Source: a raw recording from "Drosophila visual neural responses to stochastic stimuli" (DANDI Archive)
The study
The authors alter ion channel expression in single cell types of the motion-detection circuit in the fly optic lobe, to ask how the timing of excitatory and inhibitory inputs sets the speed tuning of motion detection. Direction-selective T4 cells (light edges) receive excitation from Mi1 and Tm3 and inhibition from Mi4 and CT1.

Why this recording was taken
It is one of many, from control flies and flies with manipulated channels, made to measure activity in the circuit. Here a living female Drosophila expresses the bacterial sodium channel NaChBac in Mi1; Mi1 axons are imaged by two-photon microscopy (930 nm) with GCaMP6f, brighter when calcium rises. One fluorescence panel; scale not recorded. The session used visual stimuli, but what was shown during this clip is not stored. The clip is an excerpt (raw frames 7603-8382 of 11577), four averaged per frame: 195 frames, 0-59.69 s, about 0.31 s apart, assuming 13 Hz (the series header says 3 Hz, taken as an error). Frames appear already motion-corrected; black margins, jumps or blacked-out parts can be artefacts, and horizontal stripes or uniform flicker are probably stray stimulus light. Fixed contrast, 1 px smoothing, no bleaching correction.

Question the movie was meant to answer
Does calcium in Mi1 axons expressing NaChBac change over time, and if so where, when and for how long?

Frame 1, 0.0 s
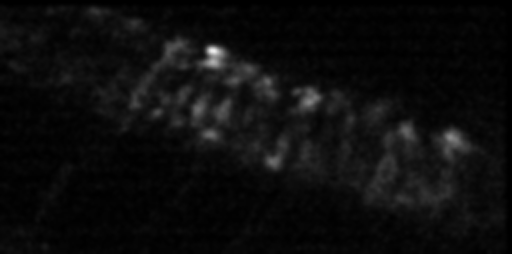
Mi1 neurons are columnar cells of the fly medulla, about one per column, so neighbouring cells sample neighbouring points in visual space. From other work, Mi1 receives glutamatergic, sign-inverting input from the lamina neuron L1, depolarizes when light increases, and releases acetylcholine onto T4 dendrites in the deepest medulla layer, M10. Normally it signals mostly with graded voltage, and calcium entry at its terminals tracks transmitter output. Here Mi1 also carries NaChBac, a voltage-gated sodium channel that opens and inactivates slowly, which could amplify or prolong depolarizations or even make them regenerative. GCaMP6f will show whether calcium then rises in individual columns, and for how long.

The Mi1 array appears as an oblique band, with slender processes crossing it side by side and swellings along both edges, as expected of columnar neurites joining layered arbors; which edge is the deep, T4-facing one I cannot tell. Calcium signal is low across most of the array but uneven: one two-lobed swelling on one edge far outshines its neighbours, and a few others are moderately bright. That swelling may belong to a cell caught in a calcium rise, but stronger GCaMP6f expression or a better-focused terminal would look the same. Only change over time can separate these.

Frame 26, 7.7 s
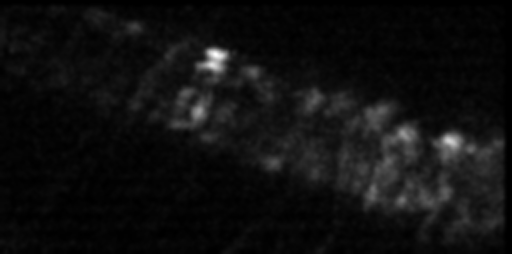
Calcium in the Mi1 array is rising and falling within about a second, mostly in groups of neighbouring columns, with brief dips that nearly all columns share. By 2.5 s the columns around the brightest swelling have lit up, including the curved neurite at that end, and by 3.7 s most of the array is active. At 4.3–4.6 s a previously dark cell at the near margin, beyond the curved neurite, flares with a swelling farther out; both are fading at 4.9 s, when the other columns also dim. Both flanks are bright again at 5.2 s while the middle lags, and activity is broad at 6.2–6.5 s. By 7.7 s, just after another shared dip, the curved neurite is almost dark, yet columns at the opposite end are bright.

Such local, opposing changes fit columns receiving different, changing luminance input through L1, though the stimulus is unknown. NaChBac may amplify or prolong each depolarization, but without a control this cannot be judged. Swellings and their connecting neurites often brighten together, consistent with depolarization spreading along a cell; the tissue is displaced during the dips near 4.9 and 7.4 s, so depth may deepen them. The brightest swelling dims strongly but never goes dark, suggesting calcium changes on top of some baseline GCaMP6f signal.

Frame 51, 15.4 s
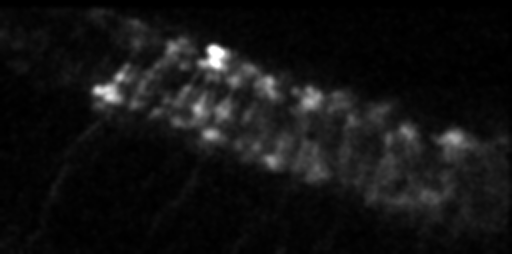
Columns in the Mi1 array keep switching calcium on and off, in shifting local groups between broad rises, and the near-margin cell that flared at 4.6 s fires again. At 8.9 s the middle columns are dark while the far end and one beaded column near the two-lobed swelling stay lit. By 11.7 s the far end has nearly faded and the near group is active. Activity spreads across most of the array at 12.6 s and collapses by 13.5 s. The far-end cells then flicker back alone at 13.8 and 14.5 s, while near and middle columns stay low, before nearly the whole array rises at 15.1 s.

The margin cell goes from dark to very bright within one 0.3 s step, at 15.4 s, including part of its neurite. A thin process leading from its swelling out of the band becomes visible too, so calcium probably rises through much of the cell. Such an abrupt rise could reflect NaChBac-driven regenerative depolarization, but strong visual drive would look the same; the neighbouring structures stay in place, so a shift in depth is less likely.

The two-lobed swelling drops to its neighbours' level at 14.2 s, so my earlier strong-baseline reading weakens: much of its brightness is transient.

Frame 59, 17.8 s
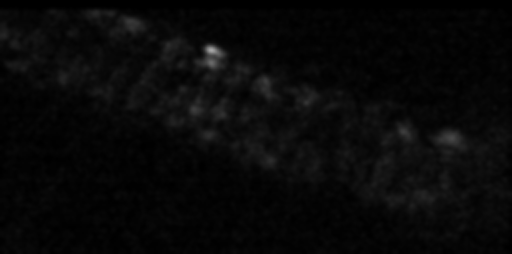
Calcium hands over from one Mi1 cell to the next at the near margin, then falls across almost the whole array. The margin cell that had just lit up is nearly dark by 16.3 s, so its bright phase was brief, while the adjacent cell with the curved neurite brightens along its length and peaks around 16.6 s. A swelling farther out follows at 16.9 s. This order would suit a luminance change moving across columns, but the stimulus is unknown.

Between 16.9 and 17.8 s near, middle and far columns dim together, as they did briefly at 13.5 s, probably because they lost excitatory drive in common. Familiar swellings stay recognizable and faint arbors beyond the near margin persist, so a large focus shift or general signal loss is less likely. NaChBac, if active here, does not hold calcium high: clearance takes under a second.

The two-lobed swelling again outshines its neighbours at 17.8 s, so higher baseline GCaMP6f signal remains plausible beneath its transients.

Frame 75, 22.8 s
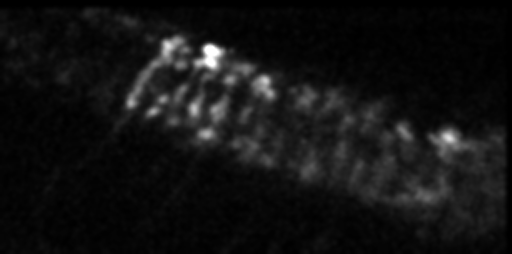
Mi1 columns restart group by group after the shared low. At 18.2–18.8 s the far-end cells light with their neurites, joined at 18.5 s by the two-lobed swelling and two neurites beneath it, while the columns between stay dark. By 19.4 s this has faded. At 19.7 s, within one 0.3 s step, the two-lobed cell, the curved neurite and the nearer middle columns jump strongly while the far end stays dark. They decay by 20.6 s. The brain shifts and the far end is partly cropped at 20.3–20.6 s, so depth may contribute to that decay.

One beaded near column is bright at 20.9 s, the far end joins at 21.2 s and the near group at 21.5 s. The curved neurite and its arbors then climb in uneven steps to a peak at 22.5–22.8 s, which suggests successive depolarizations more than one event. Changing light input probably selects the columns; NaChBac could boost the rises.

Thin processes leave the edge opposite the two-lobed swelling. Since Mi1 sends output in M9/10 and receives input in M1 and M5 (PMC6845231), these are probably the shafts running outward to those input arbors and the cell bodies, making the two-lobed edge tentatively the deep, T4-facing one.

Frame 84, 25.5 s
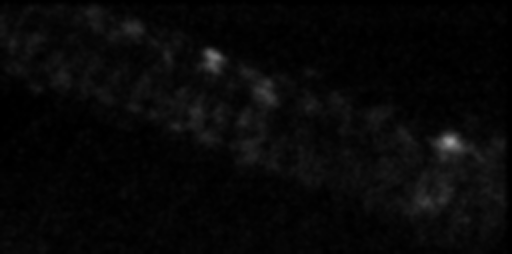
Mi1 columns go through two more rounds of local calcium signalling, then fall nearly silent together. The curved-neurite cell fades by 23.4 s, along with its neighbours. The neighbours rebound at 23.7 s and again at 24.6 s, but this cell stays dim, so its input probably fell separately. Far-end columns, including a whole connecting neurite, brighten meanwhile.

The final collapse is staggered. At 25.2 s most columns have dimmed, yet the swelling on the middle side of the two-lobed one rises again with the arbor below it, as does the outermost far-end swelling; by 25.5 s the first is faint and the second is fading. A widespread light decrement could cause this: from other work, L1 then releases more glutamate, which inhibits Mi1, partly through glutamate-gated chloride channels. NaChBac inactivation could also help end the depolarization.

Faint arbors beyond the near margin persist, even slightly clearer, arguing against general signal loss but not a small depth shift. The two-lobed and far-end swellings remain brightest, consistent with higher baseline signal.

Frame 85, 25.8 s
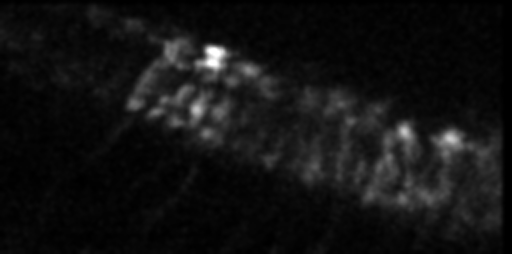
Mi1 columns regain calcium within one 0.3 s step, ending the lull. The two-lobed swelling, the beaded arbors, the curved neurite and the nearer far-end swelling with its connecting neurites all brighten three- to fivefold together, along with thin processes outside the band. Middle columns gain less, and the outermost far-end swelling, which had stayed lit, changes least, so drive probably still differs between columns.

The tissue also seems to return slightly in depth: the curved neurite, lost at 25.5 s, is sharp again, while the faint arbors beyond the near margin become less clear. Refocusing can restore outlines, but not this brightness. When the array was quiet at about its usual depth, around 17.8–19.4 s, the same neurite and swellings were far dimmer than now. Calcium entry therefore explains most of the change, and the collapse at 25.5 s was probably a real loss of calcium with a small depth shift on top. So fast a shared onset would suit a light increment relieving inhibition from L1; NaChBac could sharpen it, but a regenerative event cannot be told from strong visual drive.

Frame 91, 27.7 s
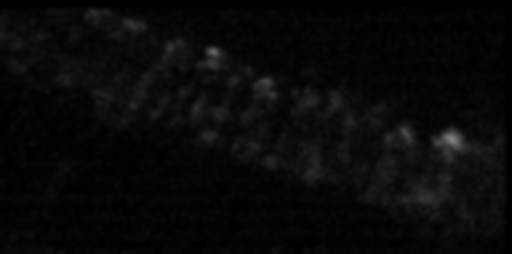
Near-margin Mi1 columns complete a strong calcium transient lasting about a second, then most of the array goes quiet. At 26.2 s the curved neurite, two-lobed swelling and beaded arbors brighten further, and two more swellings toward the middle join in, making this the broadest rise so far; far-end columns barely gain. Because the structures stay in place and only some columns brighten, this is probably real calcium entry.

The decline is staggered. The near group drops sharply by 26.8 s as far-end swellings and their connecting neurites recover. At 27.1 s the nearer of the two recruited swellings rebounds with its column, while the curved-neurite cell keeps fading. Separate L1 input to each column would explain this.

By 27.7 s the far-end swelling is the brightest. Faint arbors beyond the near margin are visible again, so depth may contribute a little to this last dimming. GCaMP6f clearance may set much of the sub-second decay; NaChBac, if active, does not hold calcium high in these columns.

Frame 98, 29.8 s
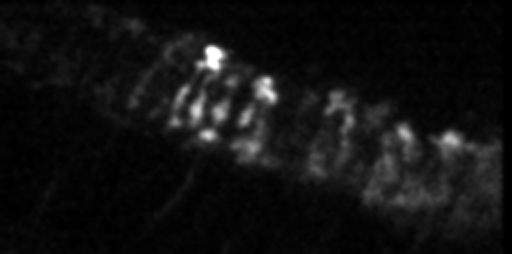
Mi1 columns at the far end stay active for over a second while the rest of the array falls silent; then the two-lobed group fires strongly. From 28.0 to 29.2 s the far swellings, neurites and arbors stay lit, with a sharp border against dark neighbours, as if their columns alone saw more light, though the stimulus is unknown. Their calcium dips partway at 28.6 s and recovers, so this is probably two or more depolarizations in succession and not one held by NaChBac. The same far-end cells also led the restart at 18.2 s.

At 29.5 s the two-lobed swelling and the beaded neurites beneath it jump within one step, and by 29.8 s adjacent columns toward the middle join, while the curved-neurite cell barely responds. The far swellings remain visible, so refocusing alone is unlikely. A thin process also appears beyond the opposite edge, probably the outward shaft of a beaded column, suggesting calcium rises there too.

The two-lobed swelling had nearly faded by 28.9 s, so its brightness is mostly transient calcium with only a modest baseline advantage.

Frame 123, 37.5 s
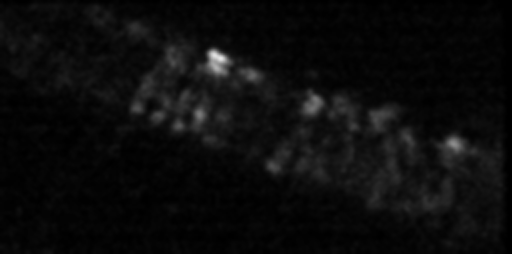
Mi1 columns go from patchy activity through two broad calcium rises, then back to separate local signals. At 30.5 s the curved-neurite cell and a far-end cell lead; at 31.1 s the two-lobed cell and the far-end columns are active, with quiet columns between them. By 32.3–32.6 s the curved neurite and its arbors light strongly with the middle columns, and the margin cell and the swelling farther out flare as well. Thin fibres outside the band brighten along much of its length, then fade with it, suggesting calcium also rises in the shafts leading outward.

After another near-group peak at 33.5 s the activity ebbs. By 35.1 s even the two-lobed swelling is weak, while a previously dim middle column stands out from its swelling to its opposite-edge foot. That argues for input specific to this column. The near group and the far end return together within one step at 35.4 s, stay high to 36.3 s and fade by 37.5 s.

A widespread brightening overlaid on local contrast would explain this, but the stimulus is unknown. Tissue movement probably contributes at 37.5 s, when the two-lobed swelling changes shape. NaChBac may enlarge these transients, but each still ends within about a second or two.

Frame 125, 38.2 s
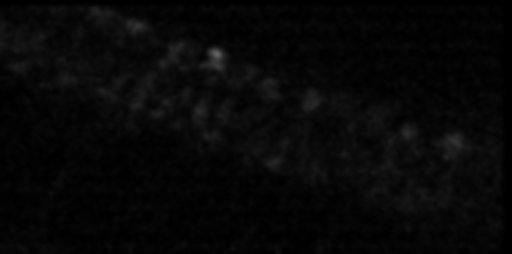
Mi1 columns lose calcium together, ending the patchy activity within about 0.7 s and leaving the array nearly silent. Most of the fall comes in the first 0.3 s, when the middle and far-end swellings, their neurites and the opposite-edge feet all dim. The two-lobed swelling declines in two steps and remains the brightest, consistent with a larger starting transient over a modest baseline advantage.

The curved neurite is still thin and sharp at 37.8 s although the array has dimmed, so this first step is probably real calcium clearance after a shared loss of excitatory drive. A widespread light decrement, inhibiting Mi1 through L1, could cause it. By 38.2 s the neurite blurs, while the swelling and arbors beyond the near margin persist or become slightly clearer and a faint swelling emerges between fading ones, so a depth shift may contribute to the later dimming. NaChBac, if active, does not keep calcium high here.

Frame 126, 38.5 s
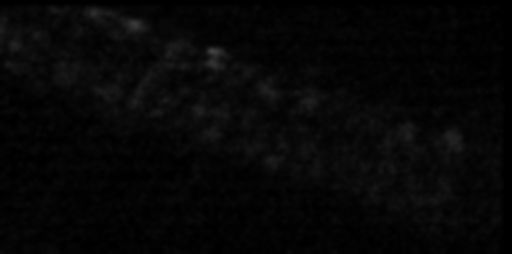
Mi1 columns stay at their low point, and this quiet now looks like genuinely low calcium. The curved neurite is thin and sharp again, and the two-lobed swelling regains its two separate lobes, so the tissue has probably returned to its usual depth. If lost focus had caused the silence, these cells should have brightened on returning. Instead, the two-lobed swelling dims further, the middle and far-end swellings fade slightly, and the neurite is barely above background. The depth shift I suggested at 38.2 s therefore probably blurred the neurite but explains little of the dimming.

What remains is probably mostly resting GCaMP6f fluorescence: it faintly outlines swellings along both edges, strongest in the two-lobed cell and the swellings beyond the near margin, as uneven expression would give. Mi1 probably lacks excitatory drive across these columns, perhaps through L1 inhibition, though the stimulus is unknown. NaChBac is not holding calcium high or triggering visible spontaneous events here.

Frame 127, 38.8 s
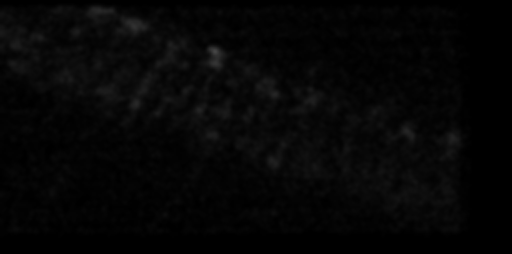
Mi1 columns remain near their low point, so the quiet has now lasted at least 0.6 s with no shared recovery of calcium. The brain moves briefly in this interval: the far side and one edge of the field are cropped by the correction, and part of the far end dims with them. The two-lobed swelling, however, keeps its two lobes at nearly the brightness it had at 38.5 s, so the near half of the array is probably still at about its usual depth.

Several thin neurites crossing the band beside the curved one, and beneath the two-lobed swelling, become slightly easier to trace, and the curved neurite looks more beaded with a brighter foot. Their overall signal hardly changes, so a small shift of the imaged plane explains this better than calcium entry. Since these neurites stay faint even when visible, low calcium still explains the silence better than lost focus. Neither renewed visual drive nor a NaChBac-driven event is evident yet.

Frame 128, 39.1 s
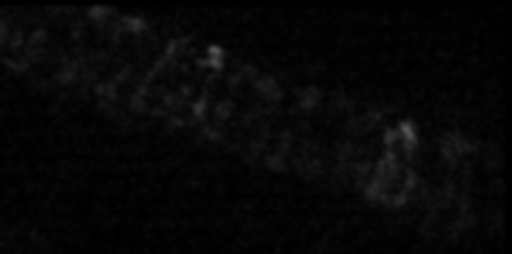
One or two Mi1 cells at the far end break the silence. Within one 0.3 s step, calcium rises in their edge swelling, in two neurites crossing the band, and in a ring of arbor at the opposite edge. That swelling was already in view but dim at 38.8 s, and at 38.5 s, with the whole field in view, it was just as dim, so the uncropped field does not explain the change. The two-lobed swelling shows the same two lobes as at 38.5 s, so at this apparently similar depth calcium entry is more likely than refocusing alone.

Both edges light together, so depolarization probably spans the whole imaged length of the cell. The columns just beyond stay weak and the middle ones nearly silent, which suggests that light input, perhaps through L1, returned locally first. The two-lobed swelling and a neurite below it gain modestly, which could be calcium or restored focus. An abrupt onset would suit a NaChBac-boosted depolarization, but strong visual drive would look the same.

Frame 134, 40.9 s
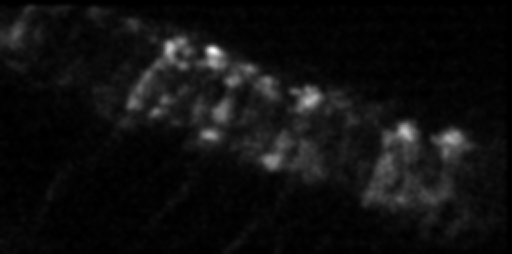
Mi1 columns end their shared silence almost in unison, then split into alternating groups. Within one 0.3 s step, by 39.4 s, calcium jumps in the two-lobed cell and the beaded neurites beneath it, two middle swellings and both far-end columns, so the local restart at 39.1 s led the broader one by a single frame. A widespread light increment relieving L1 inhibition could cause this. NaChBac, probably recovered from inactivation during the quiet, might sharpen the onset.

The curved-neurite cell responds later, rising at 39.7–40.0 s and peaking at 40.9 s. Meanwhile the farther middle swelling and one far-end column fade around 40.0–40.3 s and return by 40.9 s, while columns between them brighten and fade in opposition. The two-lobed swelling dips, peaks at 40.3 s and declines, and a cell well beyond the near margin, separate from the margin cell described earlier, lights at 40.6–40.9 s. Independent luminance input per column explains this better than refocusing, although depth shifts may exaggerate the alternation. Thin fibres outside the band also light up, suggesting calcium rises beyond the arbors.

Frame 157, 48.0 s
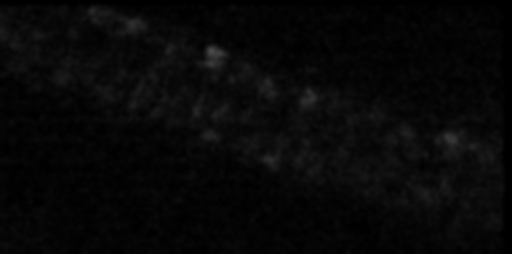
Mi1 columns alternate local calcium signals between broad dips and rises, then fall silent together. Nearly all columns dim by 41.5 s; the two-lobed and far-end cells recover first, by 42.2 s, while the curved-neurite cell lags. At 43.4 s most columns are dim again, but the margin cell beyond the curved neurite is brightly lit, together with a fibre leaving its foot. At 43.7 s the two-lobed, far-end and farther middle cells jump within one step while the margin cell is still at its peak. By 44.3 s the margin cell is largely dark, so its calcium rise was brief and probably reached the shaft leading outward.

Two neighbouring middle swellings then trade places: the nearer is strong at 44.3 s, the farther at 45.5 s, and the nearer again at 46.2–46.8 s, as the curved neurite returns. The nearer one brightens with its column, so opposing L1 input is plausible.

The farther swelling peaks once more at 47.1 s, when the tissue is slightly displaced. By 48.0 s calcium is low throughout. The two lobes and other swellings remain in place but faint, which favours shared loss of drive over lost focus. NaChBac does not prevent this clearance, which takes about 0.9 s.

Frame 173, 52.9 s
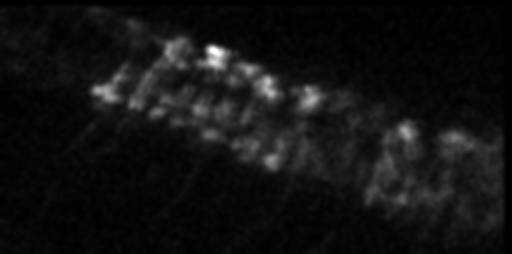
Mi1 columns restart twice from near-silence, each time in local groups. The far-end cells lead from 48.3 s, and by 48.9 s their swelling, neurites and opposite-edge arbor are lit against dark neighbours. The nearer middle cell follows alone at 49.2 s, from swelling to foot. The two-lobed cell and the beaded neurites beneath it fire strongly by 49.5 s, and the curved-neurite cell follows by 50.5 s, as the nearer far-end column goes dark. Far-end cells also led the two-lobed cell around 18–20, 28–30 and 39 s, so a repeated visual sequence is likely, though the stimulus is unknown.

By 51.4 s calcium is low everywhere. The far end and the nearer middle cell return first, at 51.7 s, and by 52.0 s the two-lobed cell is at one of its brightest. Its swelling remains faintly in place during the silence, so shared loss and return of drive explains this better than lost focus. NaChBac could strengthen the rebound but clearly does not prevent rapid clearance.

By 52.9 s activity has spread along the near and middle columns, with swellings and opposite-edge feet lit together. The margin cell's foot and a fibre beyond it also brighten, consistent with depolarization reaching beyond the arbors.

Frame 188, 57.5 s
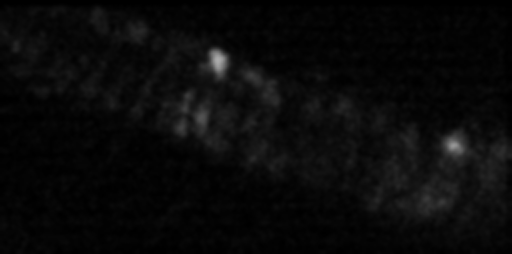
Mi1 columns pass from a broad calcium rise through local signalling to a second broad rise, which collapses within about 0.6 s and is followed by a smaller local rebound. At 53.2 s calcium has spread into the quiet columns before the far end, and by 53.5 s the margin cell's foot has already faded. Near columns then decline, and by 55.1–55.4 s the two-lobed cell is weak while two middle swellings stand out, the nearer of them with the neurites and opposite-edge feet beneath it.

At 55.7 s the two-lobed cell and its beaded neurites jump within one step, and by 56.0 s the curved neurite and the margin cell are strong too, with fibres outside the band, whereas those middle feet dim. This opposition suggests column-specific input, probably luminance, beneath a shared increase in drive. NaChBac could enlarge the rebound.

The collapse by 56.6 s leaves familiar structures sharp, so calcium clearance explains it better than lost focus. The far end revives at 56.9 s, and at 57.2 s the two-lobed cell fires again with the nearer middle column before both fade at 57.5 s. There the two-lobed swelling becomes one compact shape and the tissue is displaced, so a depth shift probably contributes; it and the outer far-end swelling remain brightest.

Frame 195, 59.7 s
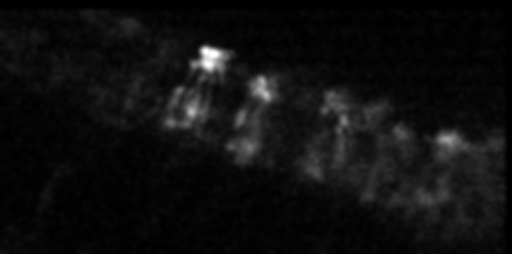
Mi1 columns reach another shared calcium minimum by 57.8 s, then restart group by group. The tissue is clearly displaced at 57.8–58.5 s, so depth adds to that dimming and to the modest rise of the farther middle cell, in swelling and opposite-edge foot, at 58.2–58.5 s. By 59.1 s the tissue is back in place and the near group is still dark, so the quiet itself is real. The middle cell has faded and the far-end swellings and arbor ring are lit. At 59.7 s the two-lobed cell with its beaded neurites and the nearer middle cell from swelling to foot jump within one 0.3 s step, while the curved neurite stays dark. The two-lobed swelling was in place but faint just before, so calcium entry explains the jump better than refocusing.

Strong onsets of the two-lobed cell now fall near 19.7, 29.5, 39.4, 49.5 and 59.7 s, each after far-end activity, and strong near-group rises fall near 16, 26, 36, 46 and 56 s. This 10 s spacing, given the assumed frame rate, is hard to explain by spontaneous NaChBac events and points to a repeated visual sequence. NaChBac may still sharpen these onsets, but only a control could show that.

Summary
Mi1 is a columnar medulla cell. From other work, L1 relays light increments to it by sign inversion, and Mi1 in turn excites T4. Here calcium in Mi1 axons changed continually, in single cells or small groups of neighbouring columns, between broad rises and shared lows. Each swelling rose almost exactly with its own neurites or opposite-edge foot (correlations 0.96–0.98), as if depolarization spread along each cell, while different cells were only partly correlated (mostly 0.3–0.7). Activity was broadest at 26.2 s, with other broad rises such as 6.2, 12.6, 15.1, 16.6, 32.6 and 56.0 s. Shared lows came near 17.8, 19.4, 25.5, 38.2–38.8, 41.5, 48.0, 51.4 and 57.8–58.8 s; around 28 s all but the far end was low. From 18 s on, the long lows recurred about every 10 s and ended in a similar order, the far-end cells before the two-lobed cell. Changing luminance input, repeated every 10 s, probably explains this. Small depth shifts contributed to some changes, notably around 25.5 and 57.5–58.5 s. NaChBac may alter responses, but it did not prevent clearance.

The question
Partly. Calcium in NaChBac-expressing Mi1 axons clearly changes, in a column-specific way. Frames at 25.5 s (low), 37.5 s (patchy), 40.9 s (separate active groups) and 59.7 s (a different set) show where and when. Rises typically stay above half-maximum for about 0.6 s, and longer, up to two or three seconds or more, in the two-lobed and far-end cells. Onsets can take one 0.3 s step and declines are often under a second. The quiet at 38.2–38.8 s, with familiar structures still visible, is the best evidence for truly low calcium. Exact durations remain uncertain because of depth shifts, GCaMP6f kinetics, clipped brightness in the two-lobed cell and the assumed frame rate. Without stimulus timing, the movie cannot show what NaChBac changed. The one control recording compared is too noisy to judge single cells, and in Kenyon cells NaChBac lowered excitability (PMC12487611), so even the direction of its effect should not be assumed.

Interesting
1. The two-lobed cell restarts near 19.7, 29.5, 39.4, 49.5 and 59.7 s, and the activity pattern of the whole array repeats at 10, 20 and 30 s more than chance allows. Recordings from two other NaChBac flies and two flies with slowpoke in Mi1 also cycle every 10 s, though with about 5 s of activity and 5 s of quiet across the array. A repeated stimulus is therefore much likelier than spontaneous NaChBac events. Confidence is high for the repeat and fairly high for a visual cause. Align the full recordings to the stimulus log, and record in darkness.

2. Adjacent columns mostly rise together but at times change in opposition, as when two middle cells alternate at 44.3–46.8 s. This could reflect local contrast or lateral inhibition. Confidence is high for column-specific change and low for inhibition. Map receptive fields with small spots and surrounds, imaging a volume with a calcium-insensitive second label.

3. Fibres outside the band brighten with the arbors, as at 32.3 and 40.9 s, and the clearest follows its own beaded column (correlation about 0.84) better than other cells. These are probably the shafts from the M1 and M5 input arbors, so calcium there may simply mark depolarization travelling inward, with or without help from NaChBac. Confidence is high for the rise and low for NaChBac's role. Image shafts, input arbors and cell bodies with voltage and calcium indicators, comparing controls with a non-conducting NaChBac.

